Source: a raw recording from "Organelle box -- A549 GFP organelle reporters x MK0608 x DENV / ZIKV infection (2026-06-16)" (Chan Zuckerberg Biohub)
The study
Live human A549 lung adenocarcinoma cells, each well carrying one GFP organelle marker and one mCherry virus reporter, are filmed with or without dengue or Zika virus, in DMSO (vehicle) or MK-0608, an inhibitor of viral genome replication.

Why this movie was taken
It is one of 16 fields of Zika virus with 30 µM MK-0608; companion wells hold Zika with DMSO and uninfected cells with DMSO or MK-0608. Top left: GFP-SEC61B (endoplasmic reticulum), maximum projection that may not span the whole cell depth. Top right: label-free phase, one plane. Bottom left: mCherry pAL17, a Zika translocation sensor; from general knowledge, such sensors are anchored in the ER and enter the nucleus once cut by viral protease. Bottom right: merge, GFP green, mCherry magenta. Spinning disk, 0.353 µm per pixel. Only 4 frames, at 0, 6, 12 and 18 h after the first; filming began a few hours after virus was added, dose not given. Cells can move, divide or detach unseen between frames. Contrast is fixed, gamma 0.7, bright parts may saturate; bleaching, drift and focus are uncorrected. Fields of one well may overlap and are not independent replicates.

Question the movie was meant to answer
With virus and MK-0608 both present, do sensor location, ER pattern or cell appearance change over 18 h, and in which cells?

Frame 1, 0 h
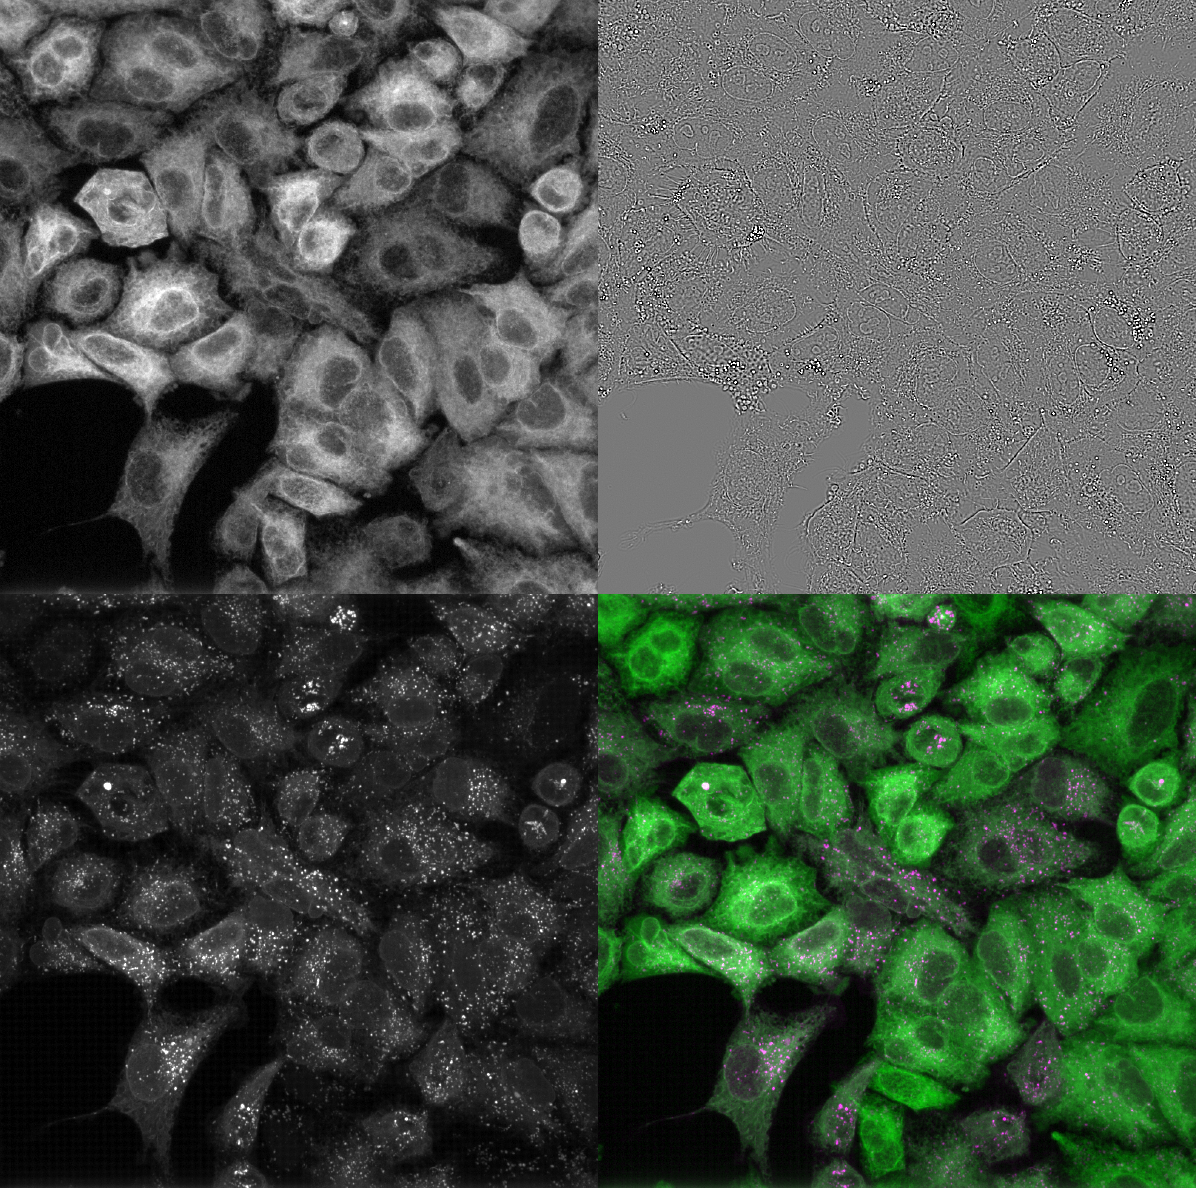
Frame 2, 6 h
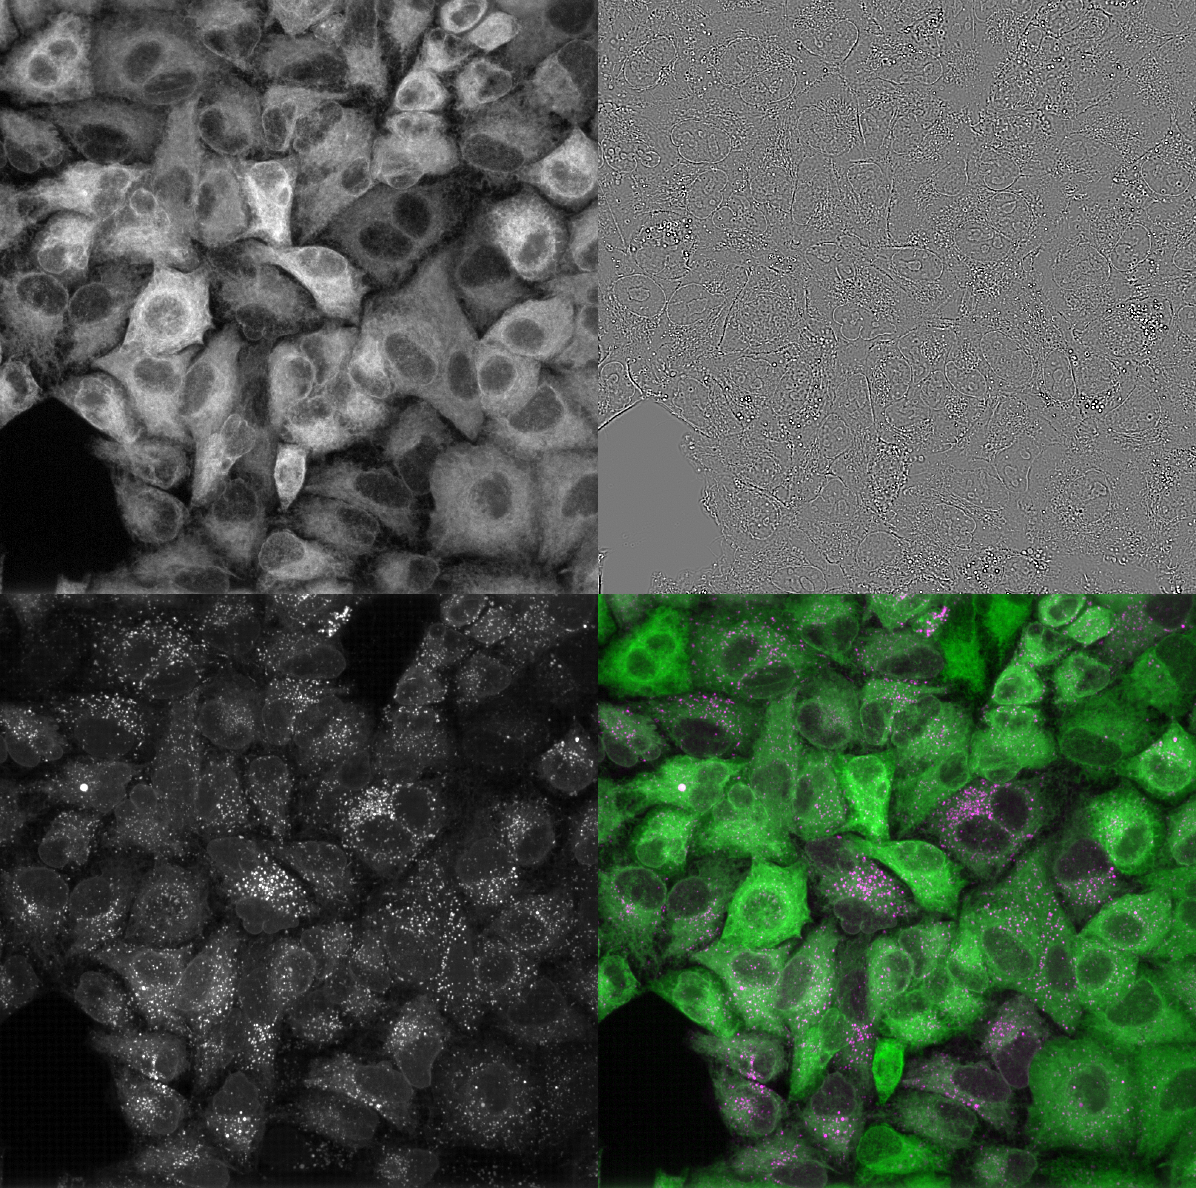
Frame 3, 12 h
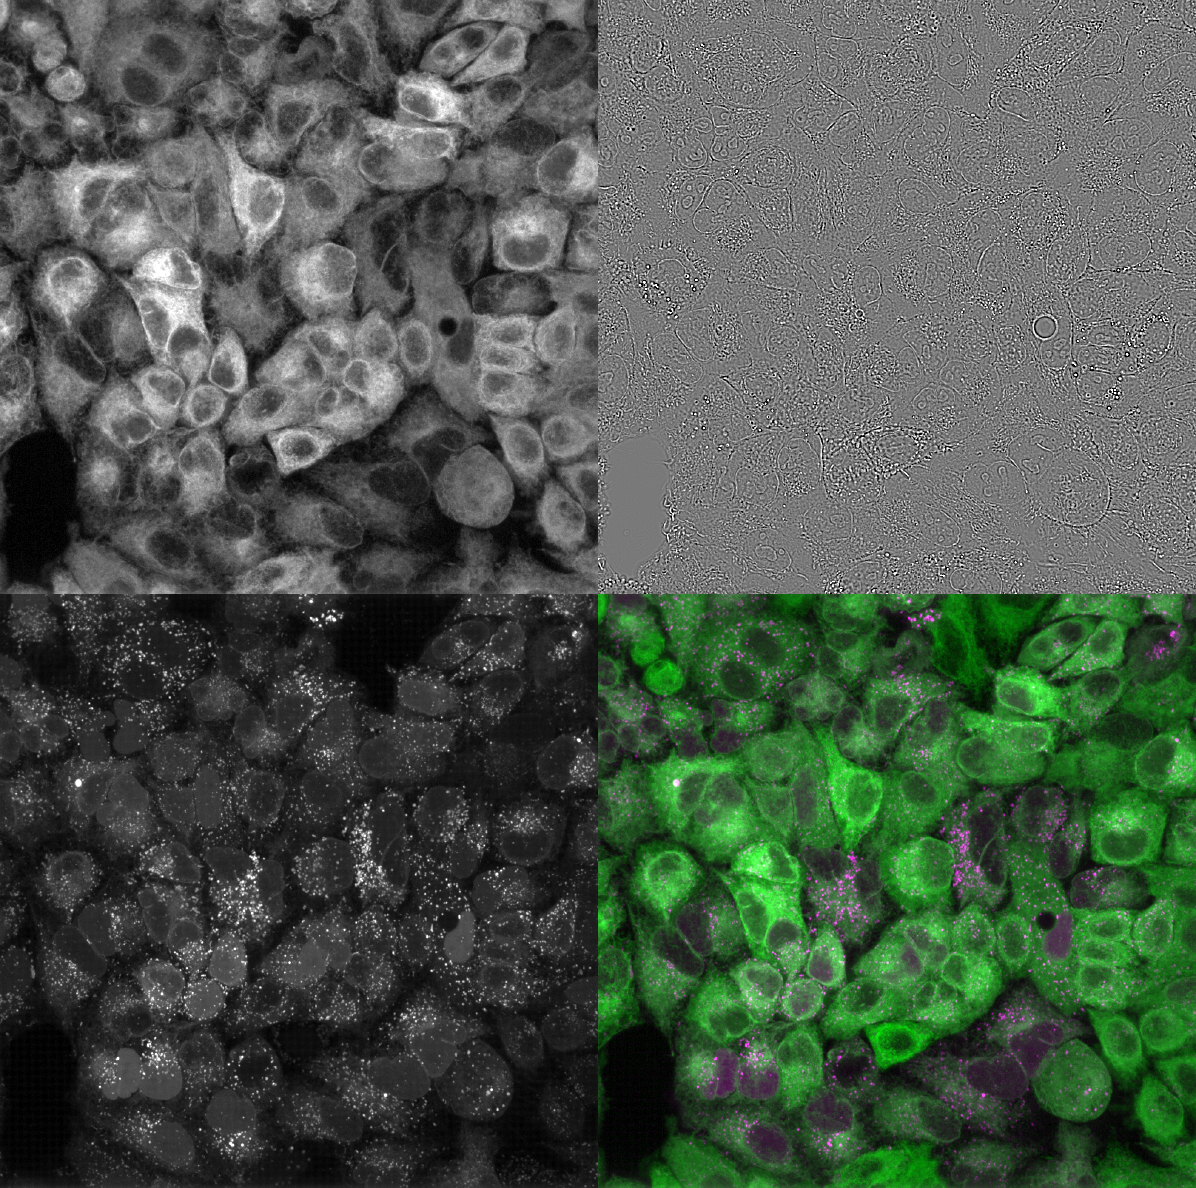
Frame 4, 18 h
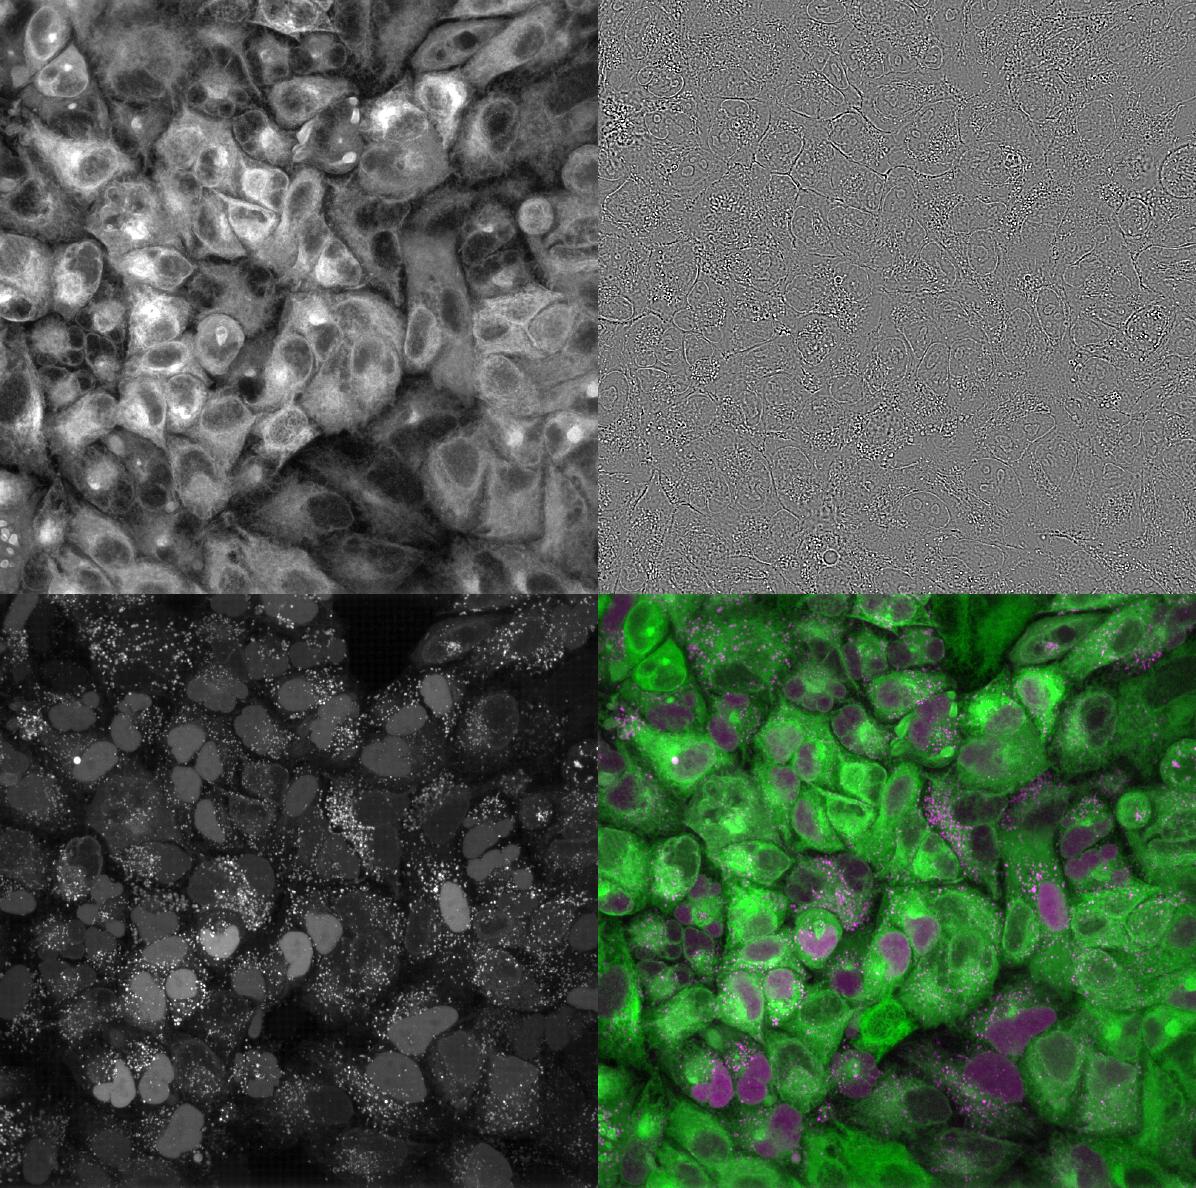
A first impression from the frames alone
Zika protease sensor is tripped in much of the sheet despite 30 µM MK-0608. Frames: no nucleus convincingly exceeds its cytoplasm at 0 or 6 h. A subset fills with mCherry at 12 h and many more by 18 h, while early responders brighten further. Established: MK-0608 targets viral RNA synthesis, not NS2B-NS3 itself. Uninfected fields with or without drug stayed negative, and drug-free Zika fields were about one frame ahead. Inference: the drug delays infection, but enough protease still builds up. Possible sources are incomplete drug activation in A549 cells, residual replication, or translation of many incoming genomes.

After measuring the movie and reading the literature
Zika protease sensor still fires, late, under drug
In one well of human lung cells given Zika virus and 30 µM of a drug meant to stop the virus copying its genome, a sensor of the viral protease still filled many cell nuclei by 18 hours, roughly six hours later than in one untreated infected well, so the drug did not keep these cells free of viral protease; why was not tested.

What could not be tested comes first: viral RNA, viral protease protein, drug level, a dose series and a replication-dead virus are all missing, and each condition is one well. The movies show that the sensor fires, not why.

The sensor is a red protein on the endoplasmic reticulum (ER) expected to enter the nucleus once the Zika protease cuts it (general knowledge). The first reader's observation holds. With Zika and 30 µM MK-0608, nuclei are no brighter than cytoplasm at 0 and 6 h, about 15 are filled by eye at 12 h and about 60 at 18 h in the main field. An automated score finds 59/253 filled at 18 h in two fields, against 0/233 in an uninfected drug-treated field over all times and 3/337 in an uninfected vehicle field. It misses most weakly filled nuclei at 12 h (6/218). Three of 3 measured early responders brighten 1.5- to 1.9-fold.

Drug-free Zika fields are ahead: 54/150 at 12 h and 65/147 at 18 h. The lag survives matching for local density (12 h, middle bin: 2/76 with drug, 19/63 without; 18 h: 20/66 and 26/72). Sensor-ER correlation agrees: drug at 18 h (0.24, 0.28) resembles no drug at 12 h (0.28, 0.27). Virus dose per well remains uncontrolled.

GFP is a maximum projection and the sensor's projection is not stated, so ER lying over a nucleus could add signal. It would not give sharp nucleus-shaped regions brighter than their cytoplasm, and identically processed uninfected fields stay negative. Averaging and excerpting play no part; size reduction and gamma are common to all fields.

The ER gives mixed support. Juxtanuclear masses like those of drug-free infection appear late and not in uninfected drug-treated cells. However, the ER score is the same around filled and unfilled nuclei in drug fields and reaches only the drug-free 6 h level. The bright-patch area is equivocal in one field.

Incomplete inhibition with residual replication is the best reading (inference, about 75%). Translation from incoming genomes alone (about 12%) would not explain a late start but is not excluded.

The nearest paper opened reports partial, dose-dependent Zika inhibition by this compound in Vero cells, EC50 1.3-20 µM, almost no antigen at 11 µM, and delayed disease in mice (PMC4862633). What is left as new is protease signal, and its timing, at 30 µM in one well of live A549 cells. The result is modest; its use is a warning that this arm is not a replication-null control.

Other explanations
1. Protease from translation of incoming genomes alone, RNA synthesis blocked (about 12%, raised after). For: the drug does not target translation or NS2B-NS3 (established); ER change under drug is weaker than sensor filling would predict. Against: such a signal should start no later than in DMSO and then plateau; here it is late and still rising. A slow readout could mimic this.
2. The lag is a difference in virus per cell or well, not a drug effect (about 15%; filling would still be real). Density is now partly tested and does not explain the 12 h lag. Virus dose per well is unknown and untested, with one well per arm.
3. Sensor leak, toxicity or nuclear rupture by drug (under 3%): 0/233 in uninfected + drug (view).
4. Display, bleaching, focus or projection artefact (under 2%): same processing leaves uninfected fields negative.
Late addition, loss or weak phosphorylation of the drug in A549, low dose or resistance are causes within incomplete inhibition that these movies cannot separate.
Percentages are judgements and overlap: rival 2 concerns the lag, rival 1 the source of protease.

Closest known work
Nearest: PMC4862633 (opened): 7-deaza-2'-C-methyladenosine (the compound called MK-0608) against Zika. Same: partial, dose-dependent inhibition (EC50 1.3-20 µM by assay); disease delayed, not prevented, in mice. Differs: Vero, bulk endpoints, almost no antigen at 11 µM. Left as new: nuclear protease signal at 30 µM in live A549 cells, with its timing, in one well.
PMC9640912 (opened): ER-anchored nuclear reporter plus ER marker; translocation from about 8 h after dengue infection, correlating with ER signal; cleaved by Zika protease. No polymerase inhibitor found in the passages read.
PMC10754076 (opened): perinuclear ER masses in step with Zika RNA from 16 h. No polymerase inhibitor found in the passages read.
PMC7157815 (opened, a check, no passage matched; abstract only): reporter of incoming yellow fever genome translation, the tool for rival 1.
PMC6300258 (not opened, abstract seen): effect of the drug on Zika in hepatocyte-like cells.

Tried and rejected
First blob detector: undercounts (14 in C4_14 at 18 h, where most nuclei are visibly filled); counts unused. Rank tests on all nuclei: not used as evidence because nuclei of one field are not independent; for the record, main against uninfected at 12 h was not different (p 0.32), at 18 h p 0.015. Bright-patch ER area: rises 4.6 to 6.5% in main, but in D4_15 only 4.6, 3.1, 3.2, 5.0%, so equivocal there. Filling at 6 h in DMSO (5/139) is barely above background. The claim of both readouts shifting together was dropped after a check. Searches on A549 activation, translation without replication and single-cell delay gave no direct match.

